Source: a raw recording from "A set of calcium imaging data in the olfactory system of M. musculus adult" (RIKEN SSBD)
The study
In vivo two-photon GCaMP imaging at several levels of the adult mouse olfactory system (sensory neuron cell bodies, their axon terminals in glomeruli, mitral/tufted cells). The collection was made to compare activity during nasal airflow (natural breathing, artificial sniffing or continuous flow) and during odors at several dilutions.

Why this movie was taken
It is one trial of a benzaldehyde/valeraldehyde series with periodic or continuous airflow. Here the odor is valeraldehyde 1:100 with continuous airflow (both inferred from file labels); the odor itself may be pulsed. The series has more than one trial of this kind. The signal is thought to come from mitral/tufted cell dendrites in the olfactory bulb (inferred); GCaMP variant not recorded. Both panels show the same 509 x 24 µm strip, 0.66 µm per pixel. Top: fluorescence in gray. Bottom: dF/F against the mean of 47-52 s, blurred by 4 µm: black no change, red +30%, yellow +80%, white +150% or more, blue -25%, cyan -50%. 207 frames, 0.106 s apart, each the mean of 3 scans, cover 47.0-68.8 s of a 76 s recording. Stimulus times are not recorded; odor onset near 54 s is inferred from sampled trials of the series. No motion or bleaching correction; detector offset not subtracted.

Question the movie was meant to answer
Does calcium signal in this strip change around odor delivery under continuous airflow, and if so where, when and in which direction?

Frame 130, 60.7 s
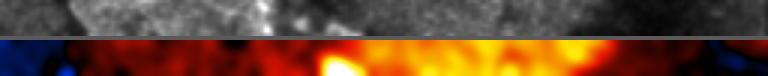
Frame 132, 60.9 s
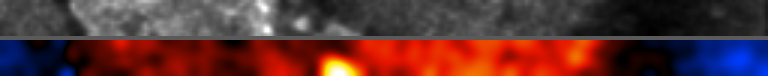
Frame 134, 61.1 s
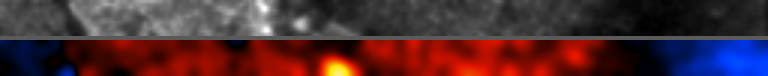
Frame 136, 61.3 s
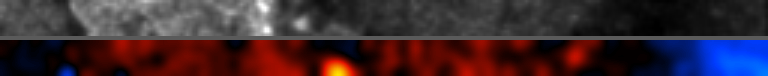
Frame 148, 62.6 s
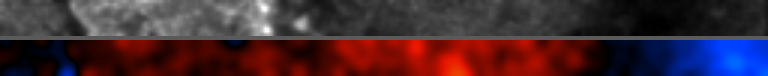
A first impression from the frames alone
Dendrites excited by every odor burst switch to a long suppression below their pre-odor calcium level. The frames show the far end near baseline at 60.7 s, about 12-22% down by 60.9 s, 20-30% down from 61.3 s, and still about 18-20% down at 68.8 s. It had followed all ten bursts with peaks of about 65-105%. The notes say that a repeat trial shows the same fall and that benzaldehyde trials, where this tissue is not excited, do not. The known role of interneurons and tonic sensory drive makes two causes possible: lasting inhibition, or lost airflow or sensory drive. My inference is that these cells were tonically active under continuous flow, so a silencing after-effect of their own odor response became visible as a negative signal. More than 8 s is long for afterhyperpolarization alone.

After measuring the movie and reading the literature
Calcium drops below baseline after odor bursts
In three of three valeraldehyde trials and none of three benzaldehyde trials, one patch of mouse olfactory bulb that valeraldehyde strongly excites dropped well below its pre-odor calcium level within about a second of the last burst and stayed low until the film ended about eight seconds later; why is untested.

What cannot be tested comes first: no calcium-independent channel, no presynaptic signal, no interleaved odors, no second animal, and nothing after 68.8 s. The cause is therefore open, and a small axial shift cannot be excluded.

What is seen: at the far edge of the strip a patch of olfactory-bulb neuropil, inferred to be mitral/tufted dendrites, follows all ten valeraldehyde bursts. After the last it falls through baseline at 60.75 s and settles at -27% raw dF/F, about -45% if display black is zero, then recovers partly to -20%. The first reader's numbers are right. The drop occurs in 3 of 3 valeraldehyde trials, one with periodic airflow, and in 0 of 3 benzaldehyde trials. It is one territory, and if file numbers are trial order the odors were run in blocks.

Benzaldehyde mildly lowers the patch instead. In the two continuous-flow trials it springs back at offset; in the periodic trial recovery takes about 4 s. So suppression without prior excitation ended fast in 2 of 3, and a tonic level to lose is likely.

Activity or optics? For activity: the near end is steady, lateral shift is small, and in Val5 and Val6 ongoing fluctuations shrink to 0.29-0.35 while brightness falls to about 0.6. Against: by its last window Val6 fluctuates about as much as dimming predicts, and Val7 (0.42 against 0.51) is barely beyond it. Fine structure correlates less well after the drop, and the drop follows resting brightness rather than evoked size. In Val7 the patch's sniff rhythm changes from opposite to in phase with the centre, but in Bz3, without a lasting drop, it also halves and shifts, so rhythm change is not proof of silencing.

The reader's interpretation is narrowed. Continuous flow is not required. Excitation is not sufficient: the centre, more strongly excited, pauses and then rises above baseline (1 of 2 strongly excited territories drops). That late rise may mean residual odor, but the far end is already lowest before it and does not deepen with it. Loss of airflow is unlikely.

Candidate causes, all untested: a pause in that receptor's sensory neurons, or long inhibition or intrinsic silencing in the column. Literature gives a lean, not a test: suppressive M/T calcium usually goes with reduced glutamate, and basal glomerular activity is partly airflow-driven. The nearest opened paper reports odor inhibition of tonic juxtaglomerular cells that ends promptly; what remains new is a fall that follows excitation and outlasts it. Projection, averaging or blur could not create it, but the excerpt hides its end. The likely source and the probable nearest precedent could not be opened.

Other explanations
1. Axial focal shift or motion (about 15%; decisive test cannot be run). For: far-end structure correlation before/after is 0.75-0.89 in valeraldehyde trials against 0.97 in benzaldehyde; the drop scales with resting brightness; in Val7 sniff amplitude relative to mean F barely changes (0.17 to 0.15); far-end baseline brightness differs between blocks (L 0.24 in Bz3, 0.12 in Val5), so the plane may have moved between them. Against: near end stable, small lateral shift, 3 of 3 valeraldehyde trials, fluctuations fall more than F in Val5 and Val6.
2. Bleaching (below 1%). Against: local, abrupt, partly recovering; baseline in Val6 and Val7 (0.144, 0.139) is not below Val5 (0.123).
3. Lateral inhibition from the centre (about 8%). For: benzaldehyde excites the centre while the far end falls; in Bz3 that fall takes about 4 s to recover. Against: it ends at offset in 2 of 3 benzaldehyde trials; after valeraldehyde the far end is lowest while the centre is at its own minimum and does not deepen when the centre rises after 62.3 s. Whether the benzaldehyde fall is lateral or receptor-level inhibition is unknown.
4. Residual valeraldehyde inhibiting the far end (about 5%). For: the centre's sniff response returns at about 3 times its pre-odor size in Val7. Against: timing; not excluded.
5. Loss of airflow (below 2%). Against: near-end sniff modulation in Val7 is 0.064 before, 0.062 after.
6. Hemodynamic absorption (about 3%, not measured). Against: speed and confinement.
7. Trial order or state instead of odor identity: cannot be excluded as the reason for 3 of 3 against 0 of 3, though only valeraldehyde excites the patch.

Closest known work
Nearest opened: PMC3578271 (passages). Tonically active juxtaglomerular neurons and a glomerulus lose calcium DURING an odor and rapidly resume firing, some with rebound. Same: calcium falls below a tonic level. Left as new: here the fall FOLLOWS strong excitation and outlasts the odor by at least 8 s, in 1 territory and 3 trials.
Others opened by passages:
- PMC8059884: suppressive M/T calcium nearly always accompanies reduced glutamate; mainly odor-period suppression.
- PMC13116878: glomerulus-specific basal activity, partly airflow-driven; no burst after-effect.
- PMC7198493: sensory neurons lacking OMP are suppressed about 4.7 s after a mechanical puff; knockout slices.
- PMC4585128: GCaMP2 M/T glomeruli respond less for minutes after 30 s odor, attributed to periphery; not the resting level.
- PMC6597857: artificial inhalation; suppression is visible only with baseline activity.
- PMC6175855: single-glomerulus optogenetic stimulation; in the passages read, neuropil signal ceased soon after the stimulus and no undershoot was described.
- PMC3610170, PMC8275716, PMC4672005, PMC5890244, PMC7335155: no matching after-effect in the passages read.
NOT openable: PMC3761593 (Patterson 2013, post-odor 'afterimage'; title from a reference list), probably the nearest precedent.

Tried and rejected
Detector offset: only bounded (raw -27%, black level about -45%). Spatial match as proof of mechanism: across columns the drop mirrors the evoked response (r -0.94 Val5, -0.97 Val6; the rest of that printout was cut off), but resting brightness explains it within the bright end. Short-window loss of fluctuation: rejected as window-biased. Rhythm loss as specific evidence: rejected because Bz3 shows part of it. Display processing: the strip is a single plane, not a projection; averaging 3 scans and 4 um blur cannot make a sustained fall, which is also in the separate gray panel; the 47-52 s baseline is not the cause, since post frames lie below nearly the whole 47-54.3 s distribution. The excerpt does hide the end of recovery, so 'at least 8 s' is a censored duration; the 76 s end was unavailable.

